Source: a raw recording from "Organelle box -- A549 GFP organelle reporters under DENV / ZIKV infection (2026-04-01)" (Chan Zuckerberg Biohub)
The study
Live A549 human lung adenocarcinoma cells, each well carrying one GFP-tagged organelle marker, were left uninfected or given Dengue or Zika virus (two replicate wells per condition, according to the archive) and imaged in 3D every 6 h on a spinning-disk confocal.

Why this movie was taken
It belongs to a survey of organelles during infection, and nobody chose it for what it shows. This is a Zika virus well (B5). Left panel: GFP-tagged TOMM20, a marker of the mitochondrial outer membrane, as a maximum projection that may not span the cells' whole depth. Right panel: label-free phase of the same field, one plane, reconstructed from brightfield. There are only 4 frames, at 0, 6, 12 and 18 h after the first; filming began a few hours after virus was added, exact delay and dose not given. Scale 0.352 µm per pixel. No channel reports which cells are infected. Fluorescence is reduced in size and shown with gamma 0.7 and fixed contrast, so the brightest parts can saturate. Bleaching, drift and focus are uncorrected. Cells can move, divide or detach unseen between frames. Uninfected and Dengue fields with this marker were also filmed; fields of one well may overlap.

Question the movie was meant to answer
Do the distribution, shape or brightness of the mitochondria, or the number and appearance of the cells, change over 18 h in a Zika virus well, and if so how?

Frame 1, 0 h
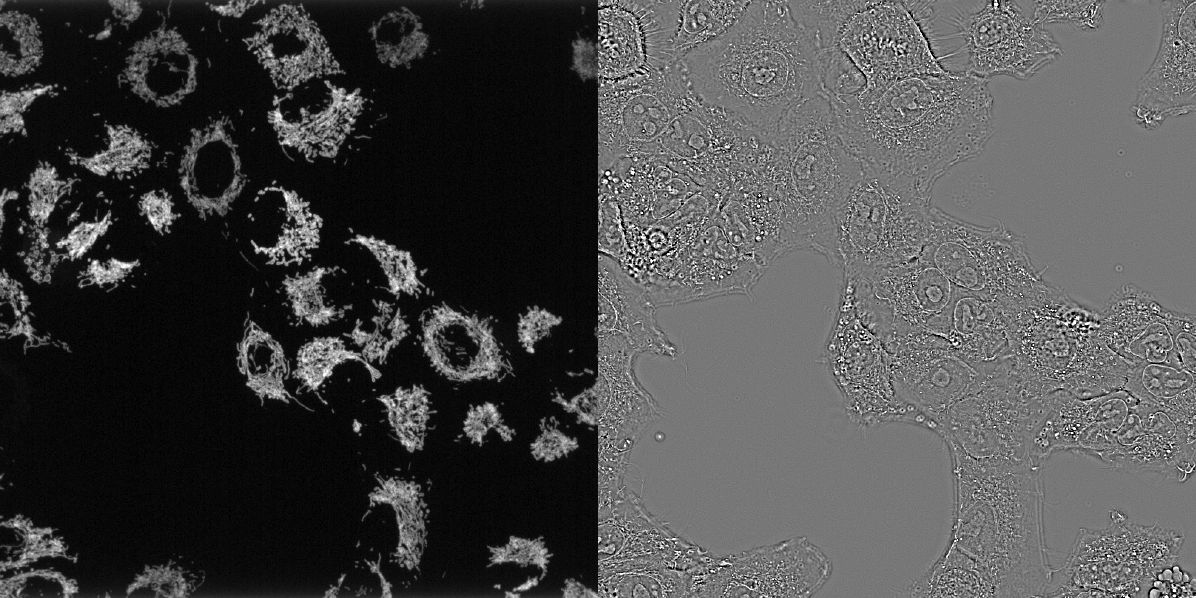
These A549 cells are lung epithelial tumour cells growing as flat, touching islands, with about a third of the field still bare substrate. Their mitochondria continually fuse, divide and travel along microtubules. TOMM20, a receptor of the import complex in the outer membrane, outlines that network whether or not the mitochondria are respiring, so the marker reports shape and position, not function. Zika virus replicates on remodelled ER membranes, which touch mitochondria. In other studies Zika fragmented mitochondria in neural cells, while elongation was reported in liver-derived cells (both in PMC7785723), and it can cause vacuolation and death. The series tests whether such changes appear here.

The population is already cycling. One large cell at the top has no nuclear outline; condensed chromosomes seem to lie in a row across its middle, in a zone free of mitochondria, and short mitochondria fill the cytoplasm around it, as expected near metaphase. A thick neighbour at the corner, held by fine retraction fibres and with clumped central material, is probably mitotic too. Most other cells are well spread, with intact nuclei and distinct nucleoli. Their mitochondria gather around the nucleus, as complete rings or one-sided crescents, leaving the thin margins nearly empty. Some cells hold long, thin filaments, others shorter pieces, and TOMM20 brightness varies, probably through expression.

A few cells are granular, and a cluster of large vesicles or blebs sits at one edge of the field. Near the left margin, beside vesicles and a round body, mitochondria are dim and swollen into hollow spheres, so a cell there is probably damaged. With infection unmarked and probably early, this variety is best treated as the baseline, not as a viral effect.

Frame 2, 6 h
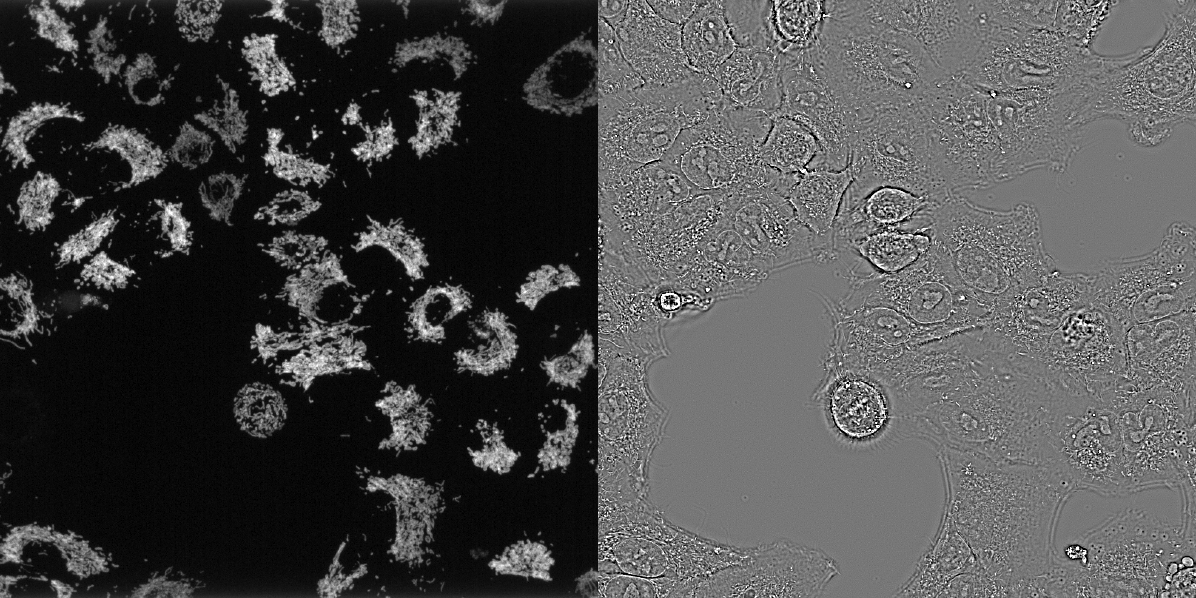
The population is still growing: cells are dividing and the islands are spreading, so bare substrate has fallen from about a third to a fifth of the field. The upper-right gap has narrowed and the lower-right one is now an enclosed pocket. At the island margin one cell has rounded up to about 20 µm across, with clumped material at its centre, and short pieces of mitochondria fill its cytoplasm. That fits mitosis, when Cdk1 promotes Drp1-driven fission so that both daughters inherit a share (reviewed in PMC8595210), though rounding before detachment or death is possible. A second rounded cell at the top edge looks the same. Two compact, sharply outlined neighbours, each with its own mitochondria, are probably new daughters, and a second adjoining pair, matched in its dim TOMM20, may be another; the divisions themselves fell between frames.

In spread cells the mitochondria still sit beside the nucleus. Complete rings are fewer than at 0 h, but few cells can be matched after 6 h of movement and division. Some networks look stubbier, yet one area holds long parallel filaments, and across the field the number of free ends per length of network has barely changed, so there is no uniform shift.

Two small refractile bodies, one beside the left-hand bare gap and one at the lower-right pocket, carry only faint, blurred TOMM20 and are probably dying cells or fragments. The first lies near the damaged cell seen at 0 h. One cell remains heavily granular. No widespread cytopathic effect is visible.

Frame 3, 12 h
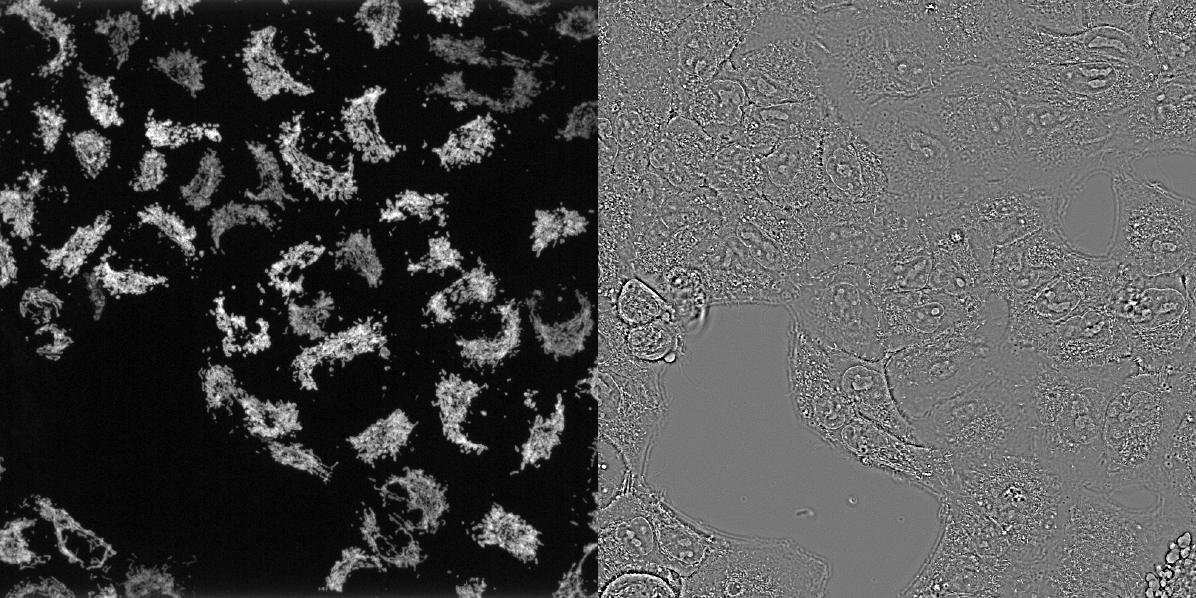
The islands keep spreading and filling with cells: bare substrate has halved again to about a ninth of the field, and the upper-right gap is nearly sealed. The rounded margin cell is gone, and flattened, compact cells now line that edge; they may be its daughters, which would favour mitosis over death. Another compact pair at the left margin, blebbing slightly and each with a small mitochondrial cluster, probably also divided recently. A large new rounded cell is cut by the lower-left edge of the field. Division is therefore continuing, as an uninfected population would also do.

The mitochondria look thicker and more rod-like in many cells, but the case for fission outpacing fusion is weak. Free ends per length of network are about the same as at 6 h, and isolated pieces still make up about 4% of the network; there are more of them mainly because there are more cells. Apparent mitochondrial width is up only about 4%, which a slight loss of focus could produce. Individual cells do differ: one central cell has a broken ring of short, thick pieces, another carries a few enlarged, rounded mitochondria, while one lower-left cell keeps long filaments and some crescents are still finely threaded. This mixture does not mark a population-wide response.

A thick, granular body with dim, blurred TOMM20 lies beside the left-hand pair, near the fragment seen there at 6 h, and may be remains of a dying cell. Vesicle-laden cells remain few, so there is still no widespread cytopathic effect.

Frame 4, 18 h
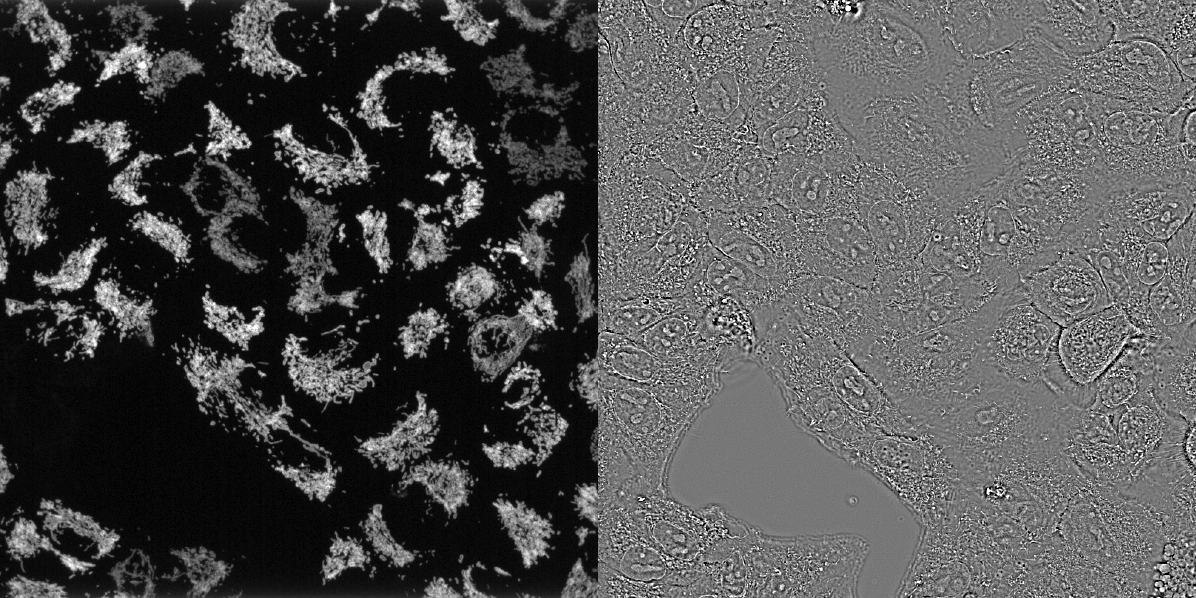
The population has nearly covered the substrate: the upper-right gap has sealed, the large lower one has shrunk, and bare area is down to about 6% of the field. By a rough count there are now about 58 nuclei or rounded cells where there were about 37 at the start, a gain that division plus some immigration can explain. The compact left-margin pair has flattened and shows nuclei with nucleoli, supporting recent division. On the right, a thick, sharply outlined cell held by retraction fibres carries a loose basket of long mitochondrial filaments. No chromosome plate is visible, and its filaments differ from the short scattered pieces of the rounded cell at 6 h, so it may be entering or leaving mitosis or simply squeezed by neighbours. More thick, rounded cells are cut by the right edge.

The mitochondria remain a mixture. Most crescents consist of short rods, several carry thin filaments, including a long thread curving from one crescent, and one cell holds a few enlarged, rounded mitochondria, as at 12 h. Free ends per length of network are no lower than at 12 h and perhaps slightly higher, so there is no sign that the network has reconnected. From 0 to 18 h they rose by only about a tenth, and an uninfected field rose by about as much, so growth, crowding or imaging can explain this slow drift without infection. Dim and bright TOMM20 cells persist, favouring differences in expression.

The granular body beside the lower gap persists, and a small refractile body lies among the lower cells. Such bodies stay few. Over 18 h there is no clear widespread cytopathic effect, though unmarked infection could be limited, mild or late.

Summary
A549 cells keep their mitochondria near the nucleus, where fusion, fission and transport along microtubules set the network's shape. TOMM20 outlines that network but does not report respiration. The clearest event is growth. At 0 h the cells formed islands, and one cell was probably near metaphase, with short mitochondria surrounding an apparent chromosome row. By 6 h two cells had rounded up with mitochondria scattered through them, and compact pairs suggested recent divisions; further compact or rounded cells appeared at 12 and 18 h. Bare substrate fell from about 33% of the field to 21%, 11% and 6%, while cells rose from roughly 37 to 58. The upper-right gap narrowed by 6 h and had sealed by 18 h. Mitochondrial networks stayed mixed, from long filaments to short rods. They looked thickest at 12 h, but by only a few per cent, which slight defocus could cause. Free ends per length of network rose by about a tenth over 18 h, without a clear burst of fission or a recovery. A few damaged cells or fragments were present from the start, and no widespread death followed.

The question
The movie answers this partly. Mitochondrial distribution stays perinuclear, and shape drifts only slightly towards shorter pieces. An uninfected field filmed with the same marker drifts by about as much, so this does not point to Zika. TOMM20 brightness differs between cells, with no clear shared trend. Cells become more numerous and crowded, as they do in the uninfected field, through probable division and possibly by moving in. Most remain attached, and few are granular or vesicle-filled. By contrast, one field of the other Zika well contains cells packed with vacuoles whose mitochondria are reduced to dots; no such cell is obvious here. That is not proof of no infection: infection is unmarked, dose is not given, and in other A549 work each tenfold lower Zika dose delayed the cytopathic effect by about 19 h (PMC9431523). One uninfected field also cannot exclude a small effect.

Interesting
1. Complete mitochondrial rings become fewer as the islands fill, from about nine to three at 12 h and five at 18 h. One of the first rings belonged to a mitotic cell, where the spindle and chromosomes probably exclude mitochondria. Crowding may polarise microtubules in the rest, but rings did not decline in the uninfected or other Zika fields, so confidence is low. Compare more fields at equal density, with microtubule and viral-protein staining.

2. Cells at the upper right carry about a third of the TOMM20 signal of bright neighbours at 12 and 18 h, and similarly dim cells are present at 0 and 6 h. The early start argues against a late viral loss; lower expression of the tagged protein is the simplest reading, and thickness may add. The difference is clear; its cause is not. Compare GFP with antibody-stained TOMM20 and a second mitochondrial marker.

3. A cluster of large vesicles or blebs stays near the lower-right corner from 0 to 18 h while neighbouring cells spread. Its presence at the start makes late viral vacuolation less likely. Thread-like mitochondria lie at the same place, so it may be a living, blebbing or vacuolated cell mostly outside the field, though a neighbour could lie beneath it. I am confident it persists, not what it is. Viability, lysosome and viral-antigen stains would tell.

